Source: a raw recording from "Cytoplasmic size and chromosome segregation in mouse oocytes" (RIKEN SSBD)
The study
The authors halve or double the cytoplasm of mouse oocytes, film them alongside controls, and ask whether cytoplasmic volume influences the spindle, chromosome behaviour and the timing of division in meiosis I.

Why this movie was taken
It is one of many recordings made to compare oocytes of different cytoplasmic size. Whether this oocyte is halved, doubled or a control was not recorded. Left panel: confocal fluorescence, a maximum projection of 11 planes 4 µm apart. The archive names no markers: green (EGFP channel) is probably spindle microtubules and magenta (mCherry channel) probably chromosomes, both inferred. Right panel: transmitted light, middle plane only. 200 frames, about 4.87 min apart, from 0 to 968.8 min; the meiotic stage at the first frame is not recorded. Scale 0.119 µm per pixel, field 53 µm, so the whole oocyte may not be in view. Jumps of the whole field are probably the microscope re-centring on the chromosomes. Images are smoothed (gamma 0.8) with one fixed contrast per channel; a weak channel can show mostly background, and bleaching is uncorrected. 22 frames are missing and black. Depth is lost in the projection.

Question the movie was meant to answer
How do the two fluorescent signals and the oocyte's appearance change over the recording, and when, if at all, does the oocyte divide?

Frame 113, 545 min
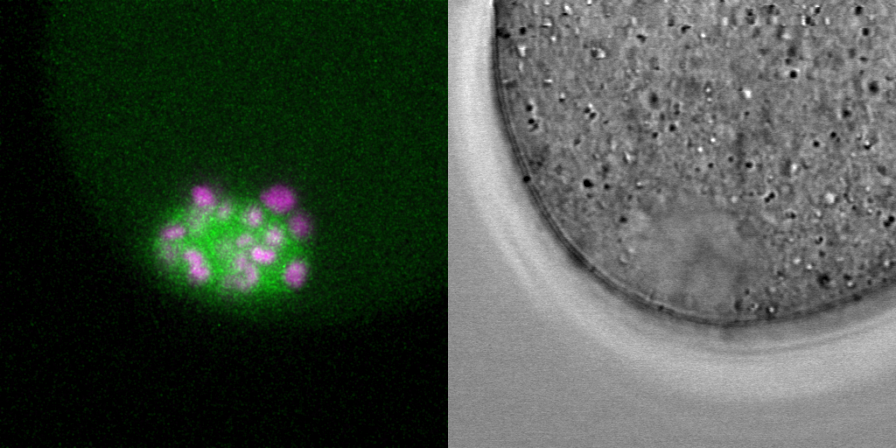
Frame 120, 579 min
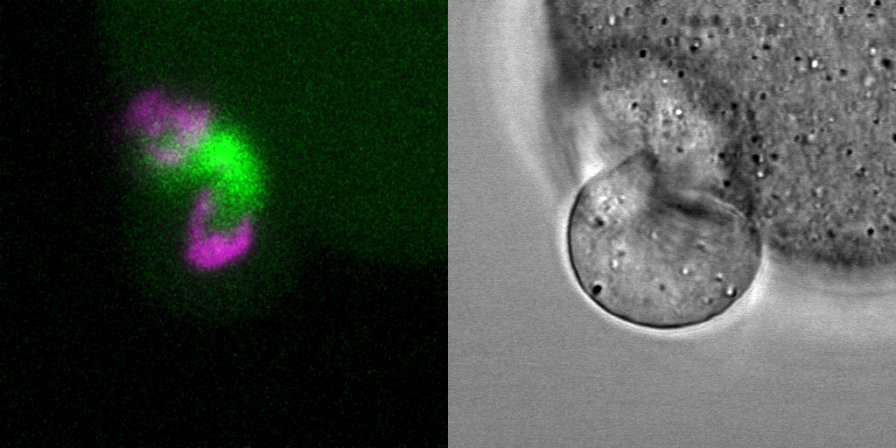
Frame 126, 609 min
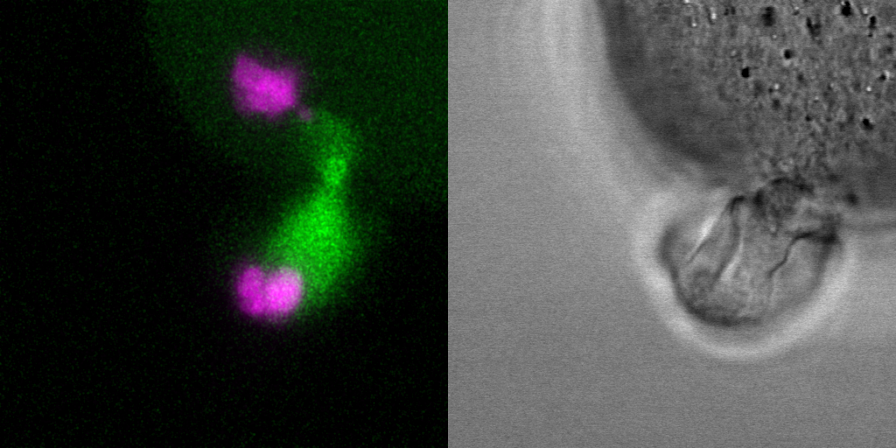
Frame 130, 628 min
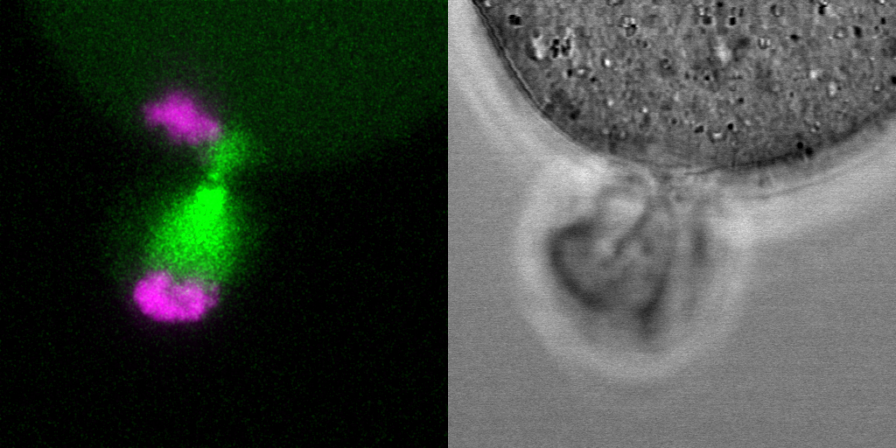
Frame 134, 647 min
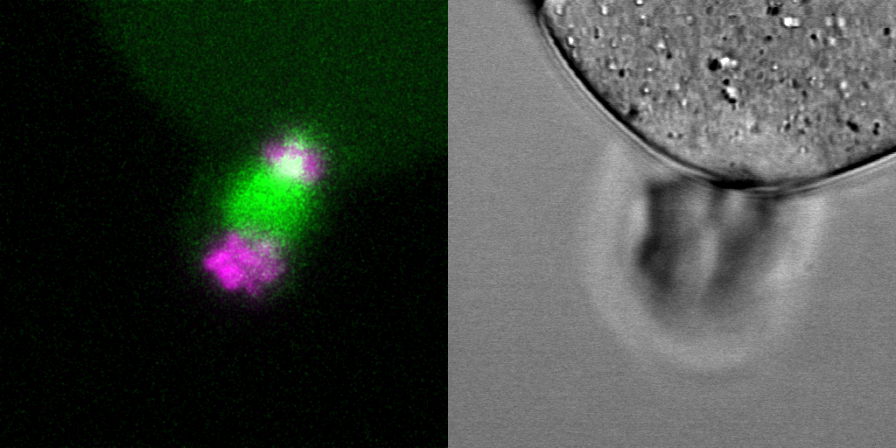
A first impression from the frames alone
Two competing protrusions form and only one survives as the polar body. Seen: at 579 min a large, smooth, rounded lobe holds one set and a crumpled bulge lies beside the other. By 609 min a single wrinkled body hangs on the oocyte with one set inside. The notes' close frames (584 to 589 min) read the smooth lobe as resorbed and the crumpled one as the survivor. Known: chromatin signals locally to the mouse oocyte cortex, and in meiosis II a similar two-cluster competition has been described. Inference: a meiosis I spindle that divides obliquely or parallel to the cortex may break symmetry late, choosing which set is discarded after anaphase onset. If the polar group biased this choice, misalignment would influence egg content.

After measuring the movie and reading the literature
Dividing egg makes two bulges, keeps one
In two of three filmed mouse eggs that divided, the first meiotic division began with the spindle lying along the egg surface and two bulges beside it; in the main movie only one polar body remained, while in the other a small chromosome-free lump was later seen beside the polar body.

The decisive test, following each bulge until one disappears, could not be completed. Two frames, leaving a gap of about 15 minutes, are missing, granule registration failed, and my outline measure gave as large a 'lobe' at frame 117, when none existed, as at 121. Which bulge became the polar body is therefore an inference.

What is seen is narrower. The cortex is smooth through frame 117. Once the chromosomes part, two bulges are visible at 118, 120 and 121: a smooth lobe holding the lower set and a rough one over the upper set. The chromosome axis is 61-77 degrees from the oocyte radius, then 2 degrees at frame 122, 48 at 125 and 28 to 1 after that. This is not a clean swing, and the circle fits are weak at the critical frames. Projected separation drops to 8.7 um at 122, consistent with tilt in depth. From 125 one wrinkled body carries one set. By eye the crumpled bulge looks the survivor, and least movement of the sets agrees, but the smooth lobe may have wrinkled or merged; wrinkling also occurs in movie L39's single polar body.

Of three dividing oocytes, two show paired bulges. In L30 the axis begins 83 degrees from radial, a furrow forms over the midzone, two lobes appear, and the axis turns to 22-25 degrees. A small chromosome-free body is later beside the polar body, probably the second lobe, though not tracked continuously; if so, it was not resorbed, against the reader's one-survivor story. L39 made one protrusion with a radial spindle, but its frame 83 reading was 69 degrees with unseparated sets, so it may have begun oblique. L20 showed no division in sampled frames. Three divisions of unrecorded treatment cannot establish that spindle angle is the cause.

The lobes are visible in single-plane transmitted light, so projection did not create them; it could distort the angles and distances.

The sequence closely matches meiosis II, where paired protrusions, furrowing, rotation and collapse of one lobe are documented. For meiosis I, non-perpendicular spindles that anchor one pole and then protrude are reported; I did not find paired lobes with one abandoned in the passages read. Cdc42 is dispensable for the first polar body, so the mechanism may differ. Bias by misaligned chromosomes is untested. The source paper itself could not be read beyond its abstract. This is best taken as a new case of a known kind.

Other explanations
1) The smooth lobe itself wrinkled into the polar body, or the lobes merged (about 35%): frames 123-124 missing, and the single polar body in L39 also wrinkles; against, the emptier, shallower look at 122. 2) Oocyte rolling or re-centring produces part of the apparent rotation: not excluded, as registration failed; about 15% as the sole cause; against, set separation and lobe form change together and L30 shows a similar swing. 3) Rough bulge is a fold or out-of-focus cortex (about 15%): transmitted light is one plane; against, at 121 the chromatin within it reaches the cell edge. 4) Blebbing from manipulation or light: treatment unrecorded, not excluded; against, lobes appear only after the sets begin to part, in both oocytes. 5) Spindle angle is not the determinant: L39 may have been oblique at frame 83 (69 deg) yet made one bulge; 3 divisions cannot decide.

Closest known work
Nearest: PMC8448345 (passages opened), mouse meiosis II: two protrusions over two DNA clusters, furrow between, rotation, collapse of the lobe over the retained set, discarded set not predetermined. Same order of events; differs in meiosis II, where the spindle is normally parallel. PMC6168559 (passages opened), mouse meiosis I: non-perpendicular cortical spindles furrow early; when one pole anchors they migrate and protrude to divide asymmetrically (n=13); cites earlier claims of parallel meiosis I spindles rotating after anaphase; says two empty protrusions form in meiosis II. PMC3179692 (passages opened): cap protrusion plus unilateral furrow rotate the meiosis II spindle. PMC3690527 (passages opened): two Cdc42-positive protrusions in anaphase II; first polar body can form without functional Cdc42. PMC7341875 (abstract only): spindle speed and asymmetry. Left as possibly new: two lobes in meiosis I with differing fates, and a chromosome-free body beside the polar body; not found in passages read, and their movies were not viewed.

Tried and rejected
Granule registration: failed. Fixed-circle lobe area: failed its no-lobe control (frame 117), so the 309 to 156 um2 fall is not used as evidence of resorption. Automated circles at 120-125: few inliers; two-cluster fits in L30 at 80-81 invalid because one set was out of view. Set brightness as identity tag: not usable, sums near equal at 120-121 (350k and 337k; 354k and 360k) but 444k and 291k at 118. Later polar-body excess (1.3-1.7 times at 125-128) is confounded by depth and maximum projection; unequal segregation not claimed. Excerpting artefact: lobes are in single-plane transmitted light and the green outline, so projection did not create them, but projection could distort every angle and separation, and missing frames could hide lobe merging.

